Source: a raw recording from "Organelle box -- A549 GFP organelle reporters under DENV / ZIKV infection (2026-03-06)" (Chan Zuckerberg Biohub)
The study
Live A549 human lung adenocarcinoma cells, each well carrying one GFP-tagged organelle marker, were imaged in 3D every 6 h on a spinning-disk confocal in two uninfected wells, a Dengue-virus well and a Zika-virus well. For this marker there are 9 Zika fields (well D3), 9 Dengue fields (C3) and 17 uninfected fields (A3, B3).

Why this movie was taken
It is one field of the Zika well D3, part of a collection for comparing organelles and cell appearance across conditions; it was not chosen for what it shows. Left panel: GFP-tagged VPS35, a retromer/endosome marker, as a maximum projection that may miss part of the cells' depth (gamma 0.7, fixed contrast; brightest parts can saturate). Right: label-free phase, one plane, same field. 0.353 µm per pixel. Only 4 frames, at 0, 6, 12 and 18 h after the first; filming began a few hours after virus was added (exact delay and dose not given). No channel reports which cells are infected. Cells can move, divide or detach unseen between frames. Bleaching, drift and focus are uncorrected.

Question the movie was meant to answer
In a Zika-exposed well, do the VPS35 signal and the cells' number, shape or texture change over 18 h, and if so, how?

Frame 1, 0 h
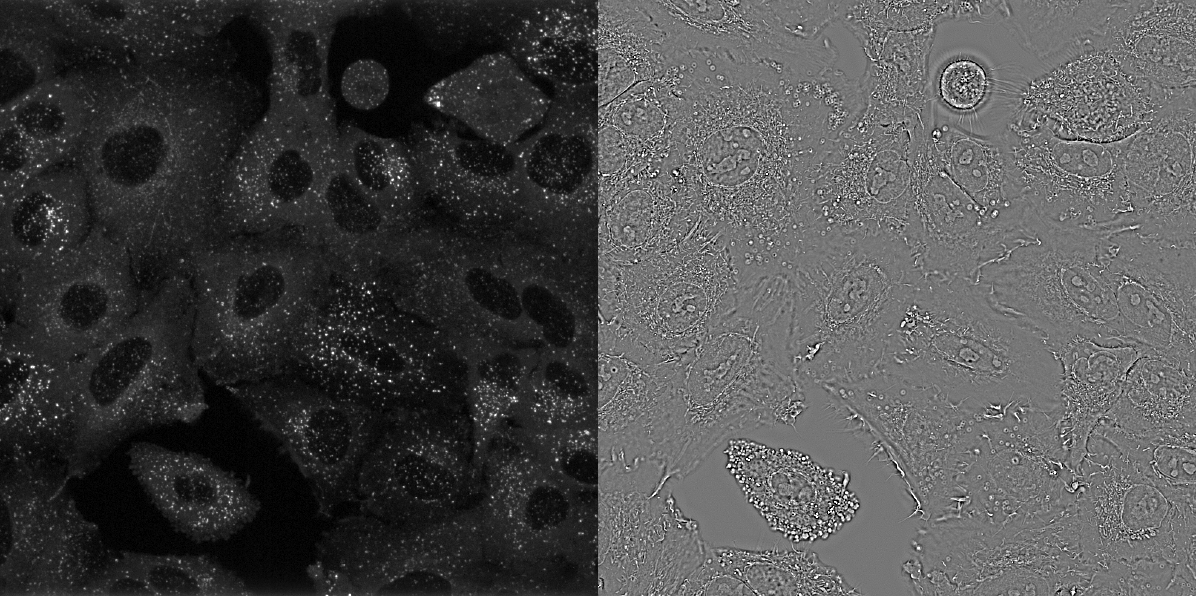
These A549 lung epithelial cells use retromer to rescue cargo from endosomes. VPS35, the core of its VPS26-VPS35-VPS29 trimer, is recruited from the cytosol to endosomal membranes by Rab7a and SNX3 [PMC6031384], where retromer helps return receptors to the Golgi or plasma membrane instead of letting them go to lysosomes. The tagged protein shows both pools here: a cytosolic haze that leaves most nuclei dark, and puncta that are probably retromer-bearing endosomes. Spots over nuclei probably lie above or below them, merged by the projection.

Zika is known to enter through endosomes and replicate on remodelled ER, so infection could disturb this sorting, but nothing here identifies infected cells.

At this first time point most cells are flat and spread in a nearly continuous sheet, with clear nuclei and nucleoli in phase. Their endosomes already differ: some cells scatter fine, dim puncta, while others hold bright ones, in places gathered beside the nucleus. Two cells show no clear nuclear exclusion of VPS35: a rounded one held by thin retraction fibres, and an angular, granular one beside it that has pulled in from its neighbours and shows no nuclear outline in phase. Cytosol fills the nuclear space once the envelope breaks down, so the rounded cell fits mitosis and the angular one probably its onset, though early death or stress is possible. An isolated cell in the lower gap is also granular but keeps its nucleus; stress, infection or recent division and respreading could explain it. With no earlier frame, this is a baseline, not evidence of a viral effect.

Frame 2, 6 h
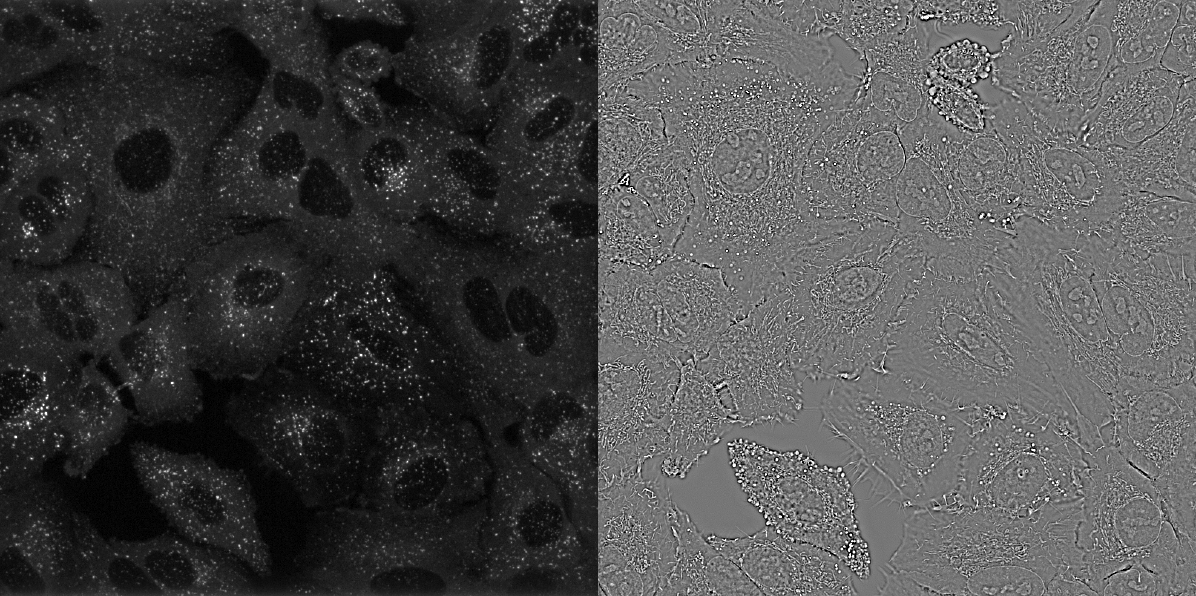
The A549 sheet is still dividing and spreading, with retromer organisation largely preserved. Where the rounded cell stood, two small, touching cells now each have a darker nuclear area and VPS35 puncta. They are most likely its daughters, which favours mitosis over early death. Both remain compact, granular and bubbly at the edge, as cells often are before they respread, though stress is possible. The angular cell has been replaced by two flat cells with clear, VPS35-poor nuclei, so it too probably divided, and its daughters have already spread into much of the upper gap. Near the lower gap, two smaller cells joined by a thin bridge occupy the place of one flat cell, probably another division, though cell movement could mimic it.

At the left, a cell with juxtanuclear puncta has given way to two adjacent nuclei, each with its own puncta, probably a further division. Just below it, a single round nucleus has become a tight group of lobes: an irregular division, a binucleate cell or a reshaped nucleus would each fit.

The isolated granular cell has survived and lengthened, and its nucleus covers more area, about 140 µm² against 100, so it is flattening although still granular.

The central cell keeps its bright scattered endosomes, and the upper one its juxtanuclear cluster, although individual endosomes cannot be followed across 6 h. Neither widespread VPS35 loss nor cell death suggests a clear viral effect yet.

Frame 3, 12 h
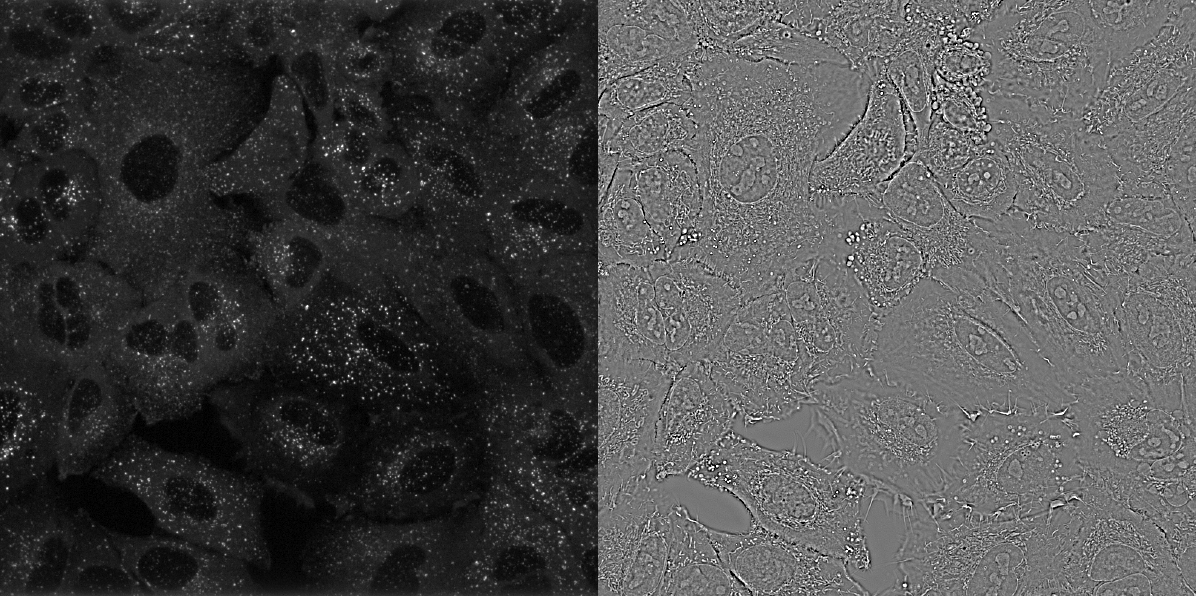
The A549 sheet keeps dividing and remodelling, and the isolated granular cell seems to be recovering: it has flattened, its nucleus now covering nearly 190 µm², reached its neighbours across the narrowing lower gap and lost some granularity, while its VPS35 puncta stay scattered. That makes a dying cell less likely. The thin bridge is gone and the left partner has spread around a clear nucleus, which fits completed division. To its right, four unequal nuclear profiles lie close together. A fine line in phase runs between the left pair and the right pair, so they are probably two neighbouring cells with lobed or paired nuclei, rather than one cell with four. The lobed group further left now looks like two adjacent notched nuclei with a similar line between them.

The upper cell with the juxtanuclear cluster has probably divided: its nucleus, about 150 µm², is replaced by two of roughly half that area in small cells, and the puncta are split and looser.

The two compact daughters remain granular. To their left, a cell that had a clear nucleus at 6 h has pulled in to an angular, granular shape with no nuclear exclusion of VPS35. It looks like the angular cell at 0 h that gave way to two, so it is probably entering mitosis. A compact, vesicle-edged cell below resembles the earlier compact daughters and may also be newly divided, but stress or infection could look alike.

The central cell keeps its bright endosomes. Retromer shows no sheet-wide change.

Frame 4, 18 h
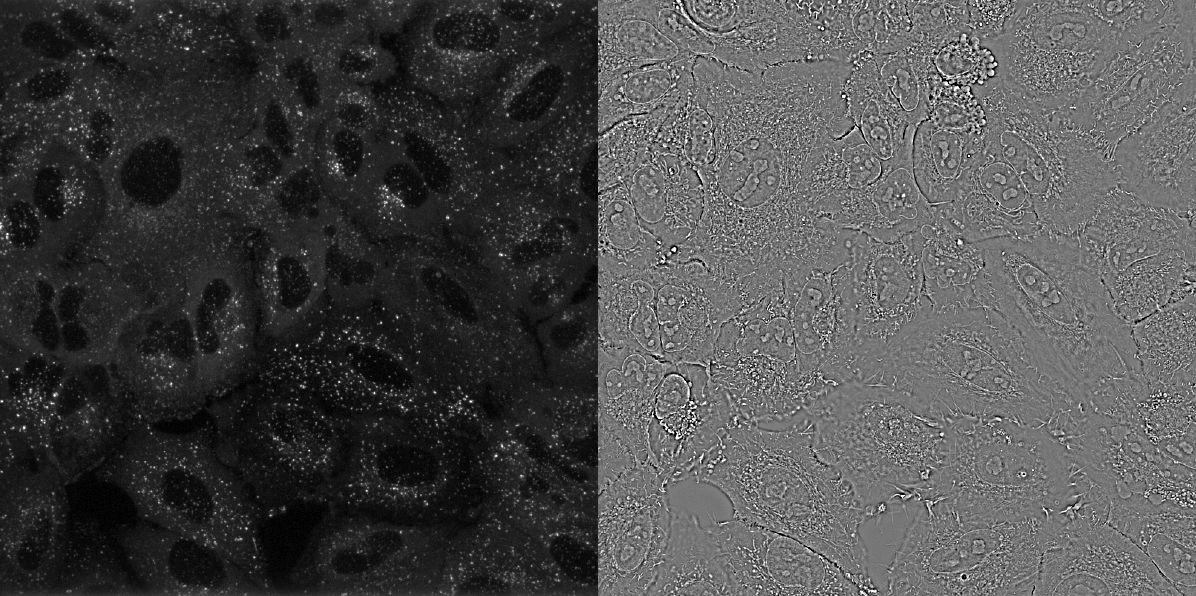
The A549 sheet continues to divide and close its gaps. The angular cell no longer stands apart: its place holds flattened cytoplasm with two small, clear nuclei. One nucleus at 6 h, no nuclear exclusion at 12 h and two nuclei now make division the likeliest reading, though a neighbour could have moved in. The vesicle-edged cell below has spread too, losing its vesicles while its endosome cluster loosens. This argues against early death.

Between them and to the side, one large nucleus has been replaced by a smaller one and a lobed one, with two small VPS35-poor spots between them. This could be an uneven division leaving micronuclei, but vacuoles would look similar without a DNA marker. Of the four grouped profiles, the right pair has become one elongated nucleus with a phase boundary beside it, which supports two neighbouring cells over one with four nuclei.

Two neighbouring cells in the upper cell's place now gather retromer puncta beside their nuclei; they are probably its daughters, each rebuilding the cluster the parent had. The central cell keeps its scattered puncta. Both compact daughters of the first rounded cell remain granular and bubbly at the edge, 12 h after they appeared. A newly compact cell at the lower left, in the place of one bridge partner, keeps a VPS35-poor nucleus and could be stressed or starting to round.

Over 18 h, VPS35 changes cell by cell, without sheet-wide loss or widespread death. Nothing here reports infection, so no single cell's change can be assigned to Zika.

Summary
Retromer, built around VPS35, cycles between cytosol and endosomal membranes, where it rescues receptors from lysosomal degradation. In these A549 cells, VPS35 appears as a cytosolic haze that mostly spares nuclei, with puncta that are probably retromer-bearing endosomes. At 0 h the cells form a nearly continuous sheet with two main gaps, a rounded cell and an angular one without nuclear exclusion of VPS35, and an isolated, very granular cell. By 6 h two cells occupy the place of each of the first two, and a bridged pair near the lower gap suggests another division. By 12 h the granular cell has flattened and reached its neighbours, the upper cell with a juxtanuclear cluster has probably divided, and a second angular cell has lost its nuclear exclusion. By 18 h two nuclei stand in that cell's place, two neighbours each hold a juxtanuclear cluster, and the lower gap has shrunk from about 2,700 to 1,100 µm². Throughout, one central cell keeps bright scattered endosomes. The sheet therefore divides and rearranges while keeping its punctate VPS35 pattern, although 6 h intervals hide endosome traffic itself.

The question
In this field, the answer is that cells multiply and fill space while the VPS35 signal stays much the same. Visible nuclei or mitotic cells rise from roughly 34 to 46 (by eye, overlaps uncertain), and open area falls from about 9% to 2%; migration across the field edges also contributes. Detected puncta stay at 51 to 54 per 1,000 µm² of cells and the median haze changes by about 5% or less, so there is no sheet-wide loss, aggregation or redistribution. Shape and texture change both ways: the isolated granular cell flattens (nuclear area about 100 to 220 µm²), while the two compact daughters stay granular and bubbly (6 to 18 h). No widespread death is visible. Three uninfected fields also close their gaps and keep steady puncta density (57 to 65), and they contain rounded, angular, compact-granular and lobed-nucleus cells too. This field has fewer puncta than they do, but already at 0 h, and two other Zika fields match them. These few fields thus show no Zika-specific VPS35 change; an effect confined to infected cells could be hidden, since infection is unmarked.

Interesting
1. Nuclear abnormalities: a round nucleus at left becomes lobed by 6 h and then two adjacent notched nuclei, and small VPS35-poor spots lie near a lobed nucleus at 18 h. Zika raises mitotic errors and micronuclei in neural progenitors [PMC5180086], but uninfected A549 fields here also have lobed and paired nuclei. Confidence: high for the lobed shape, low for faulty division or micronuclei. Test: DNA and membrane labels with filming every few minutes, in infected and uninfected wells.

2. Unequal respreading: the angular cell at 0 h is replaced within 6 h by two flat cells, whereas the rounded cell's daughters stay compact for at least 12 h. Crowding, stress or infection could delay them; compact bubbly cells also occur in an uninfected field, where some respread. The difference is clear, its cause unknown. Test: caspase and viral-antigen staining, plus division tracking in uninfected cultures.

3. Inherited endosome patterns: the central cell keeps bright scattered puncta for 18 h, while a juxtanuclear cluster loosens as its cell probably divides and reappears in two neighbours. Endosome position may be re-established after mitosis, perhaps around each daughter's centrosome. Confidence: high for the central cell, moderate for the division. Zika replication sites also cluster beside the nucleus in A549 cells [PMC13288479], so position alone says little. Test: frequent imaging with a centrosome marker, plus EEA1 and double-stranded RNA staining.

